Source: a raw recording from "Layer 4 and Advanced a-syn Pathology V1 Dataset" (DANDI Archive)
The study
Alpha-synuclein preformed fibrils, which seed Lewy-like aggregates, were injected into mouse primary visual cortex (V1), and neuronal calcium was later imaged there in living mice. Thy1-jRGECO1a mice cover the late stage, 11-13 months after injection.

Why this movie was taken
It is one of many recordings made to follow V1 activity, and was not chosen for what it shows, so it may be uneventful. It shows mouse 1235 at 13 months, in a run labelled DG (read as drifting gratings); stimulus times are not stored. The file does not say whether this mouse got fibrils or was a control. Two-photon imaging of jRGECO1a, a red calcium indicator in excitatory neurons, brighter when they fire; it does not label aggregates. Left: fluorescence. Right: rise above each pixel's 30th percentile in this clip, black 0% to white +16%; fine speckle is noise and embossed edges are tissue motion. The clip is a 59.6 s excerpt (raw frames 632-1231 of 1500, 10 per s), 4 averaged per frame, about 0.4 s apart, rigidly aligned (shifts up to 6 px) and smoothed, so brief events are blurred. Scale not recorded; the view may be rotated or mirrored.

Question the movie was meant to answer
Does fluorescence in this field change during the run, where and when, and can any change be told from noise or tissue motion?

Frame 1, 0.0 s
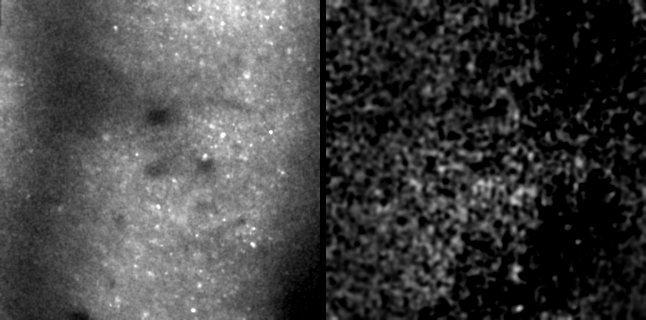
Excitatory neurons in this mouse's visual cortex carry jRGECO1a, which brightens when spikes open voltage-gated calcium channels and calcium binds the sensor. In healthy V1, drifting gratings drive orientation-tuned cells through thalamic and local cortical input, so active cell bodies flash above a neuropil signal summed from many dendrites and axons. The wider study asks whether late alpha-synuclein pathology alters this activity; this animal's treatment is unknown, and aggregates are unlabelled.

Here the tissue is mostly diffuse neuropil with no clearly outlined bright somata, which fits sparse firing, a plane rich in processes, or limited resolution. The compact bright puncta may be sensor accumulated in lysosomes, known for jRGECO1a, or age-related lipofuscin; processes or boutons are also possible. The dark round gaps are probably vessels cut across or unlabelled cell bodies, and the broad dim band is probably the shadow of a vessel lying above.

At this moment no cell stands out as firing. The neuropil shows a faint, grainy elevation on the side near the dim band and toward the lower middle, while the opposite flank sits near or below its baseline. That uneven pattern could be weak population activity, but a small tilt or depth shift of the brain would produce it too.

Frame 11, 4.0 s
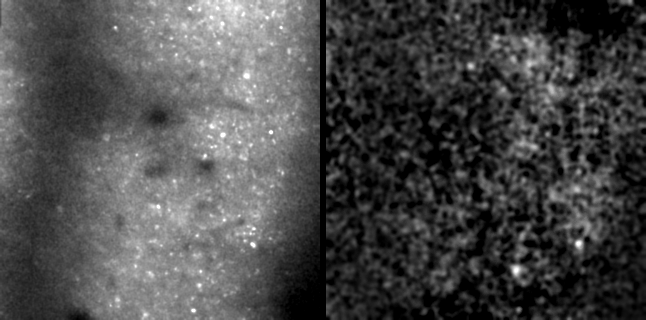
The neuropil on the flank away from the dim band, at or below its baseline for the first three seconds, brightens abruptly between 3.2 and 4.0 s. The rise is diffuse and grainy, spanning upper and lower parts of that flank, and no cell-body-shaped flash appears within it. Many dendrites and axons taking in calcium together, during a visual response or a change in arousal, could produce this; jRGECO1a is fast enough to report such an onset.

A small depth or tilt change is at least as plausible. The lower-middle neuropil that was faintly raised earlier is no longer the strongest region, so the pattern has shifted sides rather than risen everywhere, and some puncta on the brightening flank look slightly crisper. Of two compact spots in the lower field, one stays raised throughout while the other fades and returns with the flank. Both may be bright puncta moving through focus, though small active processes remain possible.

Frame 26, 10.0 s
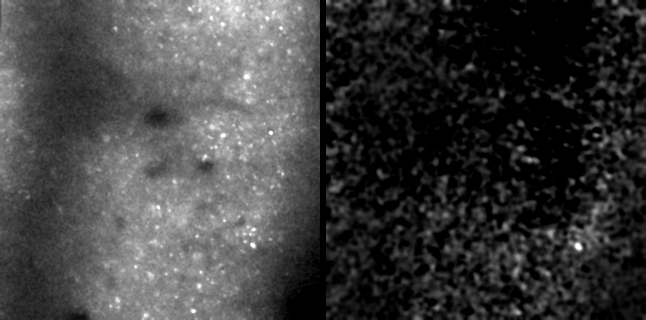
The neuropil's rise peaks at about 4.4-4.8 s and does not settle into a sustained response; it returns in pulses that move. By 6.0 s it is concentrated in a band across the upper part of the flank away from the dim band, while tissue just below falls to or under baseline. The band has faded by 7.2 s, and by 8.8 s an arch-shaped patch nearer the middle of the upper field has risen about 7%. By 10.0 s most of the upper and central neuropil is at or below baseline, leaving only a weak elevation lower down.

Successive groups of dendrites and axons could in principle produce this, and jRGECO1a could follow such rises and falls. Yet no cell body flashes, and paired gains and losses suit tissue moving through focus better. At 10.0 s the dark central gap looks broadened sideways and nearby residual specks are stretched, favouring motion at this moment. Of the two compact lower spots, one keeps some of its rise throughout while the other pulses, almost vanishing at 5.6 and 9.2 s and recovering by 10.0 s, so they do not behave as one unit; neither is clearly a firing cell.

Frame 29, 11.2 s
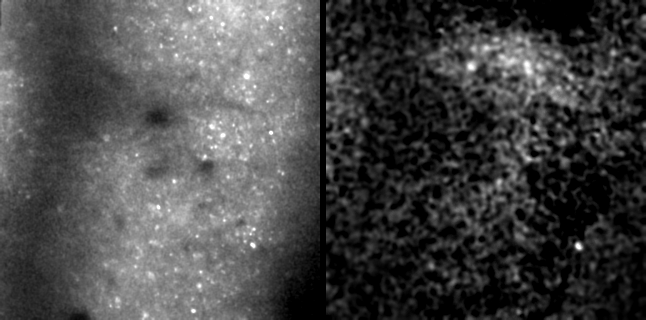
The neuropil in the upper field swings from below baseline to a rise of about 6.5%, matching the one at 8.8 s in place and size: still dark at 10.0 and 10.4 s, it lifts by 10.8 s and strengthens by 11.2 s into an arching patch, with a weaker extension down through the centre. If this is calcium, many dendrites and axons are filling together over about a second, as a grating response or an arousal shift could cause. Two small spots inside the patch brighten with it, but they are puncta-sized, not cell bodies.

The rise is again paired with losses. The tissue along the top edge stays below baseline, and the lower outer flank, weakly raised at 10.0 s, drops below it. Puncta in the upper and central field gain contrast as the patch appears, proportionally more than the neuropil brightens, so a tilt or focus shift remains the likelier explanation, although local activity could be superimposed. The compact lower spot stays raised while the tissue around it darkens, so it is not simply following the neighbouring neuropil.

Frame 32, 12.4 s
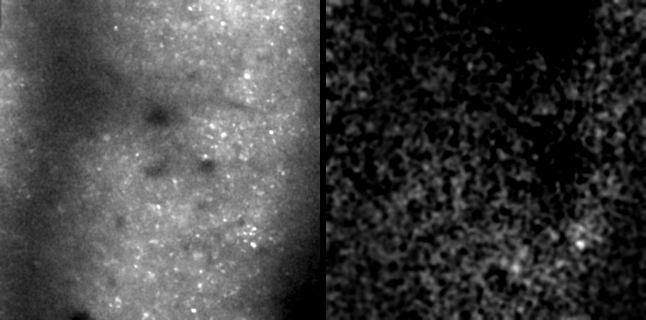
The upper neuropil's rise collapses within about a second. The arching patch weakens by 11.6 s, is nearly gone by 12.0 s, and most of that tissue lies at or below baseline by 12.4 s. jRGECO1a could follow such a fall as dendrites and axons clear calcium, so the speed alone does not exclude activity.

The location again argues for motion. As the upper patch fades, weak elevation appears in the central and lower neuropil at 11.6-12.0 s, then gathers at 12.4 s around the compact lower spot and a second small patch nearby. A travelling wave of activity could do this, but several upper and central puncta also soften or smear by 12.4 s, as expected if tissue tilts or shifts through focus. One upper spot stretches into a short streak at 11.6 s, either a process or a displaced punctum. The compact spot loses about half its rise at 11.6 s and regains it by 12.4 s together with its surroundings, so it too follows the lower tissue's cycle. No cell body flashes.

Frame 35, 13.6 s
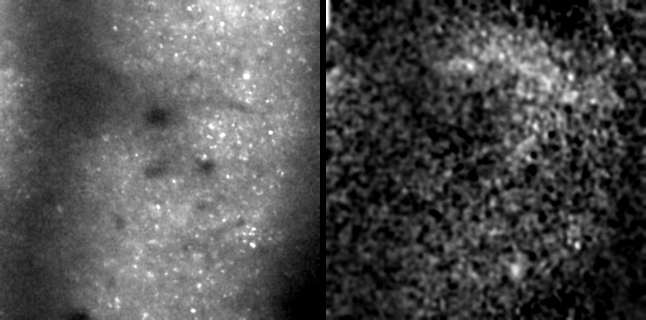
The upper neuropil brightens again in nearly the same arch-shaped territory as at 8.8 and 11.2 s. It begins weakly on the outer flank at 12.8 s, spreads inward at 13.2 s and strengthens sharply by 13.6 s, with a fainter extension toward the central puncta. The repetition could mean that the same dendrites and axons are recruited again every 2.4-2.8 s, but a brain returning to the same position or depth would also brighten the same tissue. Without stimulus times, a match to the gratings cannot be read off directly.

Motion is clearly present at 13.6 s: central puncta leave bright-dark pairs, a bright strip at the field's edge suggests a sideways shift, and puncta and the central gap look crisper. Calcium could add to the diffuse arch, but the short oblique streak below it is not a secure dendritic event. In the lower field, the spot within the punctum cluster weakens while its more diffuse neighbour stays raised. No cell body flashes.

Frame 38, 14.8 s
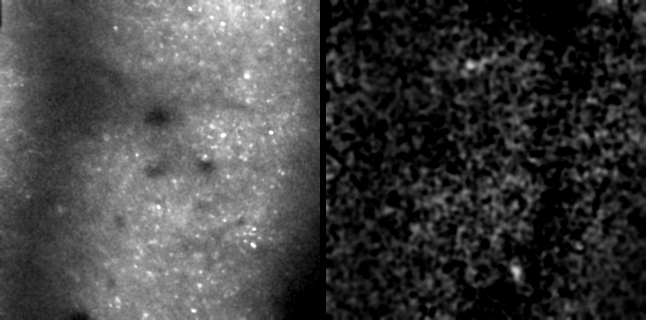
The upper neuropil's latest rise peaks at 14.0 s, about 9% above baseline, and then collapses. The arch strengthens beyond its 13.6 s level, with a broader extension down through the central puncta, then weakens by 14.4 s and is almost gone by 14.8 s. A brief, synchronous calcium rise in many dendrites and axons could fade this fast with jRGECO1a, and the smooth, widespread brightening at 14.0 s leaves room for real activity.

The fall still looks coupled to tissue movement. At 14.4 s the outer flank drops below baseline while the lower-middle neuropil stays weakly raised. The sideways displacement of the central puncta is largest at 14.0 s, with the arch, and has mostly gone by 14.8 s, so the brain is returning as the arch disappears.

One small spot inside the arch outlasts it, as does the diffuse lower spot, whereas the punctum-cluster spot almost vanishes at 14.4 s. They therefore do not all follow their surrounding neuropil: active processes or boutons are possible, but puncta at different heights passing through focus would do the same. No cell body flashes.

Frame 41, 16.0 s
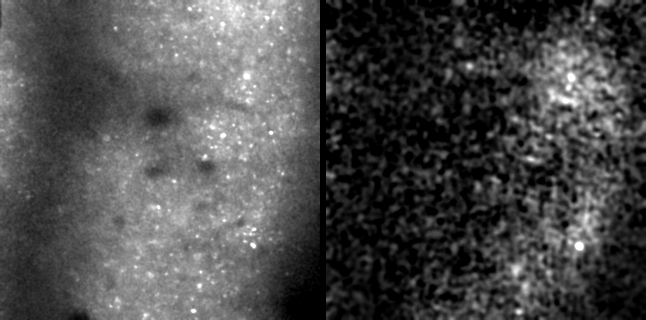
The neuropil on the flank away from the dim band brightens again, broadly as it did at 4.0 s. It starts as a weak strip at 15.2 s, gains a strong upper patch by 15.6 s and broadens inward by 16.0 s, with a second focus around the lower punctum cluster. Dendrites and axons sharing visual or arousal-related input could fill with calcium this way over about a second, and the diffuse part of the rise leaves room for that.

The sharpest gains, however, fall on existing structures. Two puncta already bright in the raw fluorescence light up, one in each focus, and short streaks lie along a thin dark line, possibly a vessel, and on the rim of a dark gap. Tissue on the dim-band side stays near or below baseline. Displacement or refocusing probably explains these features, making the streaks poor evidence for dendritic calcium events. The cluster punctum, almost lost at 14.4 s, is now as bright as the display allows, and the diffuse lower spot strengthens too, so both rise with the tissue around them. No cell body flashes.

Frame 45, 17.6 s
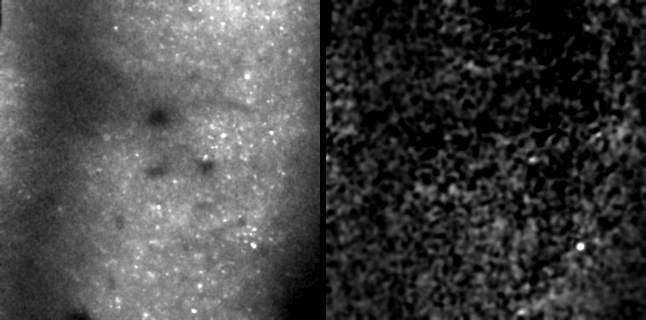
The upper neuropil forms its arch again, then loses it. The flank patch spreads inward by 16.4 s, and at 16.8 s the strongest part lies nearer the middle of the upper field while the outer flank dims. The arch is faint by 17.2 s, and that tissue is below baseline at 17.6 s. Arches at 8.8, 11.2, 14.0 and 16.8 s make a rhythm of about 2.4-2.8 s. Grating-driven calcium in dendrites and axons could recur like this, but so could rhythmic body movement. At 16.4-16.8 s central and lower neuropil rise too, which leaves more room for population activity.

The inward sweep, like that at 12.8-13.6 s, takes roughly half a second and could be a travelling wave or tilted tissue crossing focus. A bright-dark pair at an outer punctum shows displacement, and the gap-rim streak rounds up into a known punctum, so it was not a dendrite firing. The cluster punctum stays raised while its diffuse neighbour fades, so they remain uncoupled. No cell body flashes.

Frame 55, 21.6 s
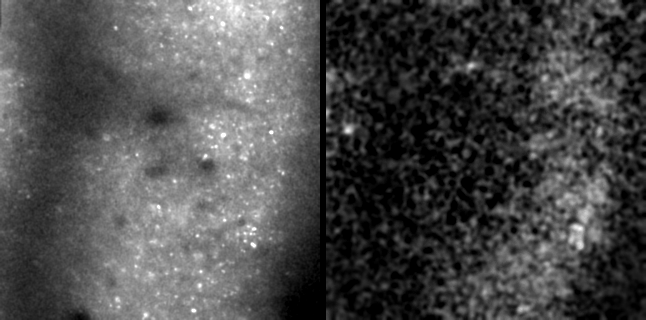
The neuropil repeats its cycle. After falling close to baseline across the field at 18.4 s, it lifts weakly on the flank away from the dim band at 18.8 s, forms another arch with a central extension by 19.6 s, and is below baseline there at 20.4 s. The flank then brightens again, reaching the lower punctum cluster by 20.8 s and strengthening by 21.6 s. Arches have now recurred every 2.4-2.8 s since 8.8 s, often preceded by the flank. Timed visual input to dendrites and axons is a poor fit if this run shared the 4.0 s repeat seen in the dataset's other grating recordings; slow body movement or, speculatively, breathing or heartbeat aliased by the frame averaging fits better.

The cluster punctum, strongly raised at 17.6 s, nearly vanishes at 19.6 s. By 21.6 s the cluster shows an elongated, multi-punctum gain instead, favouring tissue displacement or refocusing over one active process. The upper arch spot and a spot beyond the dim band outlast the arch; small processes remain possible, but no cell body flashes.

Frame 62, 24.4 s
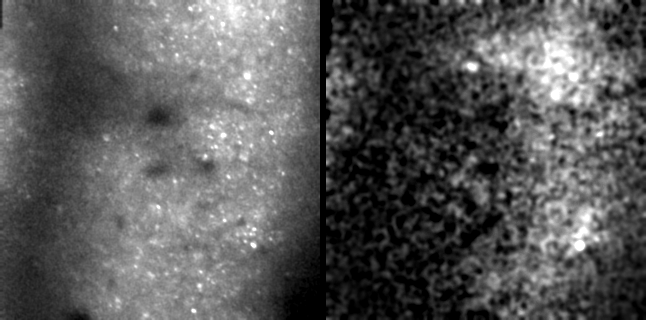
The neuropil goes through a slightly weaker cycle, then its strongest rise so far across the field. The flank's gain moves inward into an arch at 22.0-22.4 s that reaches about 5%, little below the one before. By 23.2 s most of the field is near or below baseline, with a weak flank strip remaining. That strip intensifies through 23.6 and 24.0 s, and by 24.4 s it has gained about 9% along both upper and lower flank and spreads inward as a broad arch while central tissue recovers. Dendrites and axons loading calcium more strongly on one cycle, as with a preferred grating or higher arousal, could explain this unequal size. So could a larger tissue movement.

Movement still has direct support. The strongest gain stops abruptly near the thin dark line, probably a vessel, and one of its bright points falls on a punctum already visible in the raw fluorescence. The cluster's elongated gain also becomes one round punctum, and upper and central puncta gain contrast as the tissue brightens. The spot beyond the dim band dims by about half near 23.2 s but does not disappear. Population activity may be superimposed on the diffuse part, but no cell body flashes.

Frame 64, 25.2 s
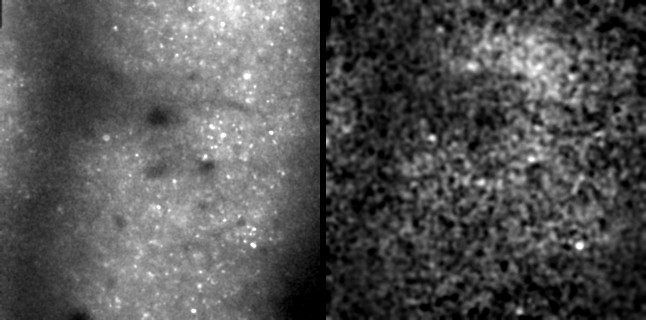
The upper neuropil's strong rise moves inward and then subsides. At 24.8 s the arch reaches about 9.5%, its highest so far, but its strongest part has shifted from the outer flank toward the middle of the upper field, and by 25.2 s a weaker patch remains there. The lower flank loses half its gain, while dim-band-side tissue, slower to rise at 24.4 s, climbs to about 5%. Calcium passing through successive groups of dendrites and axons could do this, but the opposite changes on the two sides fit tilted tissue crossing focus better. This arch follows the previous one by about 2.6 s, keeping the rhythm.

Focus evidence comes from puncta: contrast in the upper field climbs by about 16% between 23.6 and 24.8 s, clearly more than the neuropil itself, a punctum beside the dim band, blurred at 24.4 s, is crisp and raised by 25.2 s, and the gap-rim punctum brightens as well. Calcium should not favour puncta if they hold sensor in lysosomes, which responds poorly in cell bodies [PMC4846379]. The upper arch spot keeps most of its rise, and the cluster punctum outlasts its diffuse neighbour. Some neuropil activity may be superimposed, but no cell body flashes.

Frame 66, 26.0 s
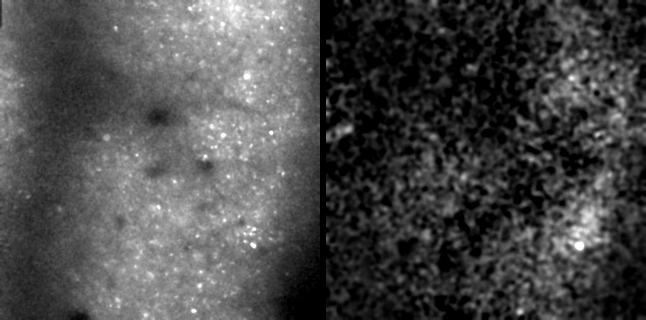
The neuropil leaves its arch phase and returns to its flank phase, restarting the cycle. The upper patch breaks up by 25.6 s as the tissue around the lower punctum cluster begins to brighten. By 26.0 s that lower focus is strong and a second, weaker one lies higher on the same flank, while upper-central neuropil falls below baseline and the dim-band side loses part of its gain. Separate groups of dendrites and axons could alternate like this if gratings or arousal recruited them in turn, but a repeating tilt of the brain through focus would produce the same exchange.

The puncta again favour focus. The one beside the dim band loses about a third of its gain by 26.0 s and looks softer in raw fluorescence, and the gap-rim punctum fades too. The spot beyond the dim band never left and now looks like a short streak. The cluster punctum stays raised as its diffuse neighbour recovers around it. Some calcium may contribute to that diffuse gain, but no cell body flashes.

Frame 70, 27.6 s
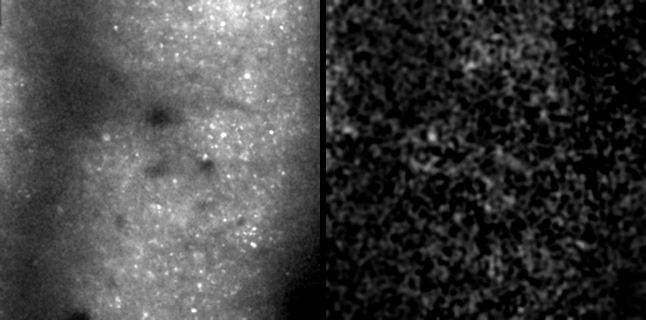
The flank neuropil peaks, then drains over about a second, and the arch that should follow is barely there. At 26.4 s both flank patches are strong and the lower one spreads toward the bottom of the field. They weaken through 26.8 and 27.2 s, and by 27.6 s the flank is near or below baseline, leaving a faint patch of about 2.5% in the upper middle and some tissue near the central gap. The weak arch falls on the earlier rhythm, so the cycle persists with uneven strength. Calcium clearing from dendrites and axons could give this gradual fall, but smaller tissue movement would also explain a weaker cycle.

The puncta still favour focus or displacement. The cluster punctum holds its gain to 26.8 s, then loses more than half of it by 27.6 s as the flank drains, and looks elongated in raw fluorescence, while the punctum beside the dim band brightens from 26.4 s. An outer-flank punctum is raised at 26.8-27.2 s, then fades. No cell body flashes.

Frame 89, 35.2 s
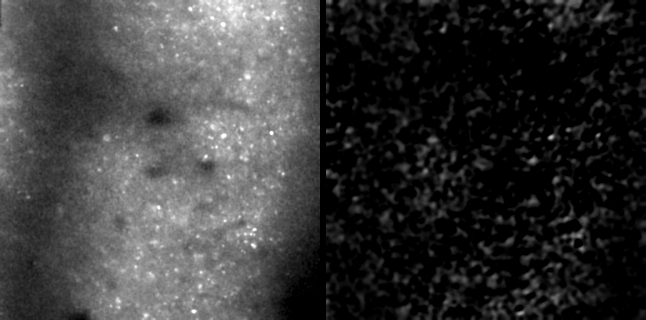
The neuropil next to the dim band takes its turn: by 28.8 s its dendrites and axons brighten by about 5% in a broad patch around the punctum there, while the lower outer flank falls below baseline. A local calcium rise could look like this, but opposite changes across the field again fit tilting tissue, and the brightest point is a known punctum. The patch has faded by 30.0 s, when the whole outer flank is dark.

After that the neuropil stays low, but its cycle does not stop. Small upper-field rises at 29.2, 31.6 and 34.0 s, each only 2-3% from trough to peak against 5-9% in most earlier cycles, keep roughly the same spacing, with a weak flank strip at 31.2 s; the upper field is largely below baseline at 32.8 and 35.2 s. Population activity may be lower, but smaller movement would shrink the pulses, and a slow focus drift or bleaching would lower the level. The spot beyond the dim band peaks near 29.6 s, outlasts its surroundings to 31.2 s, then fades, so a small active process remains possible. At 35.2 s sharp edges on central and flank puncta show displacement. No cell body flashes.

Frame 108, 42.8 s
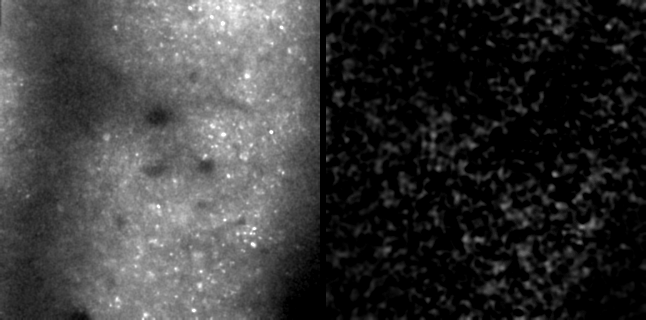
The neuropil's alternation strengthens after the quiet stretch. An upper patch is weak at 36.4 s, dark at 37.6 s while the outer flank lifts slightly, and a clearer arch forms at 38.8-39.2 s, when central tissue rises too. By 40.4 s the upper middle is dark again and the flank is raised; a faint arch follows near 42.0 s. The spacing of 2.4-2.8 s matches the earlier rhythm, so the flat stretch after 30 s was a weakening, not an end.

The strongest gain is a diffuse diagonal band through the lower flank, already clear at 40.8 s, peaking near 6% at 41.2 s and nearly gone by 42.8 s. Dendrites and axons could fill with calcium together here, and the mild rise elsewhere leaves room for shared input. But the band runs along the border of the dark corner, where a slight shift of tissue or shadow, possibly a vessel's, would make a large fractional change. Its brightest points fall near known puncta, favouring movement. The sharp edges seen at 35.2 s have largely subsided, and no cell body flashes.

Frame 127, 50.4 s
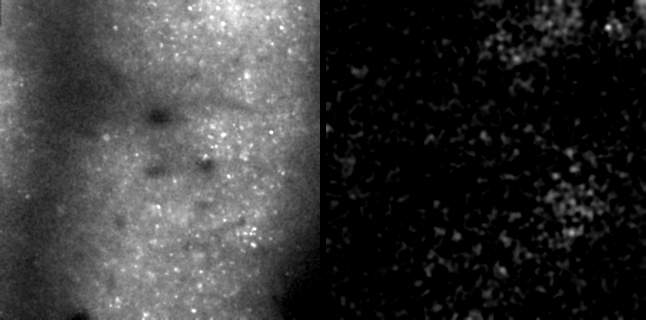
The neuropil runs through three more cycles, the last much the strongest. Dendrites and axons of the lower flank brighten modestly at 44.0 s, a weak arch joins them at 45.2 s, and both have largely faded by 46.4 s. A second weak upper patch appears at 47.2-47.6 s. After a near-baseline moment at 48.0 s, the flank rises by 3-5% along almost its whole height at 49.2 s, with a small arch at 49.6 s. Shared calcium entry driven by gratings or arousal could contribute, but the rise stays mostly on the flank: the dim-band side and the far field gain little.

By 50.4 s the middle of the flank is below baseline, leaving an inward-shifted upper patch and a smaller one above the punctum cluster. jRGECO1a could report a fall over 1.2 s, but the familiar order and position suggest tilting tissue, and puncta across the field gain contrast as the neuropil rises, then lose it. An outer upper spot, on a known punctum, brightens from 48.0 s, peaks by 49.6 s and stays raised to 50.4 s; better focus or a small active process could explain it. No cell body flashes.

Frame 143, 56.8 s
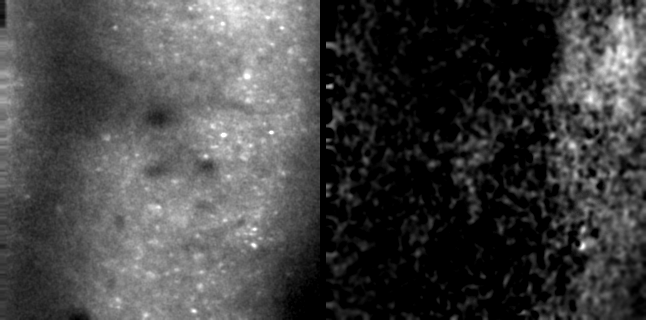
The brain makes a large movement at 56.8 s, and the upper flank neuropil and the dark corner brighten strongly. Before that, the familiar cycle continues weakly: the flank is raised at 51.6-52.4 s, its middle is below baseline at 53.6 s, and it recovers by 54.8 s. Gains spread inward across the upper field by 55.6 s, but reach only about 1% in the arch territory and 3% on the upper flank, while lower-middle and dim-band-side tissue stays below baseline. Shared calcium entry into dendrites and axons remains possible there, with no better support than before.

At 56.8 s, punctum contrast drops about a tenth centrally and more in the upper field, showing lost focus, though most central puncta remain visible, and edge padding marks a large sideways correction. The flank brightens along its full height and into the dark corner, by over 7% in the upper flank and corner but about 2% in the lower flank, while upper-middle tissue falls below baseline. Realignment probably holds the puncta in place but slides the shading across them, inflating the signal where tissue is dim.

The outer upper spot stays raised through 55.6 s, then loses more than half its gain with the movement, weakening the active-process reading. No cell body flashes.

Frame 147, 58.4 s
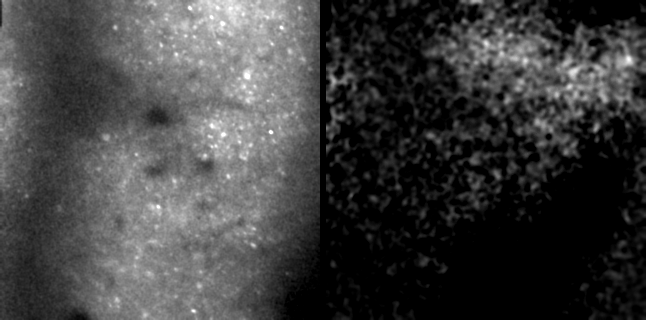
The brain recovers from its large movement, and the neuropil passes again from flank phase to arch. The sideways displacement has partly gone by 57.2 s, when upper and central puncta are still at their dimmest; they regain contrast through 57.6 and 58.0 s, yet the upper flank stays raised. Sliding shading during realignment therefore cannot explain all of that gain; residual tilt or depth error, or real calcium, must contribute. By 58.0 s the upper-middle neuropil starts to rise, and by 58.4 s a broad arch of about 5% joins it to the flank, with weaker central gains. Dendrites and axons could be filling together here.

The lower flank instead falls below baseline from 57.6 s in a widening diagonal wedge, reaching about 8% below by 58.0-58.4 s, the largest loss so far, and its puncta lose more than a quarter of their contrast. Puncta fade there proportionally more than the neuropil, so tissue leaving focus is likelier than neuronal silencing. One outer-flank spot is bright from 57.2 s; it lies deeper into the field than the one seen before the movement and only appeared with it, so it is probably another punctum brought into focus. No cell body flashes, so these frames show real fluorescence changes but no securely neuronal event.

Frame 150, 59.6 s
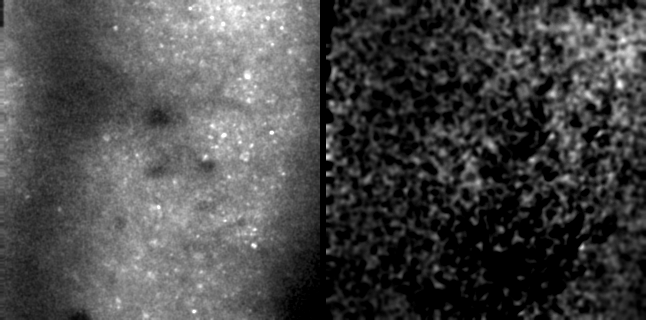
The upper neuropil's arch peaks at 58.8 s, near 7%, stays broad but weaker at 59.2 s, and has lost about half its height by 59.6 s, leaving its strongest remnant on the upper outer flank. Dendrites and axons clearing calcium could fade this fast with jRGECO1a. However, the lower-flank wedge climbs back to about baseline between 58.4 and 59.6 s as the arch falls, and its puncta regain contrast, so tissue returning through focus explains both sides better. That recovery also argues against the wedge having been silenced neurons.

The outer-flank spot stays raised as the arch fades, so a small active process remains possible, but stronger grain in the last frame makes it and other specks unsafe as events.

The clip ends without a cell-body flash. Neuropil fluorescence changed repeatedly, mainly along the flank and upper field, beyond speckle noise, but its main rhythm followed punctum focus and could not be separated securely from motion. This does not show that V1 was silent, and says nothing about pathology.

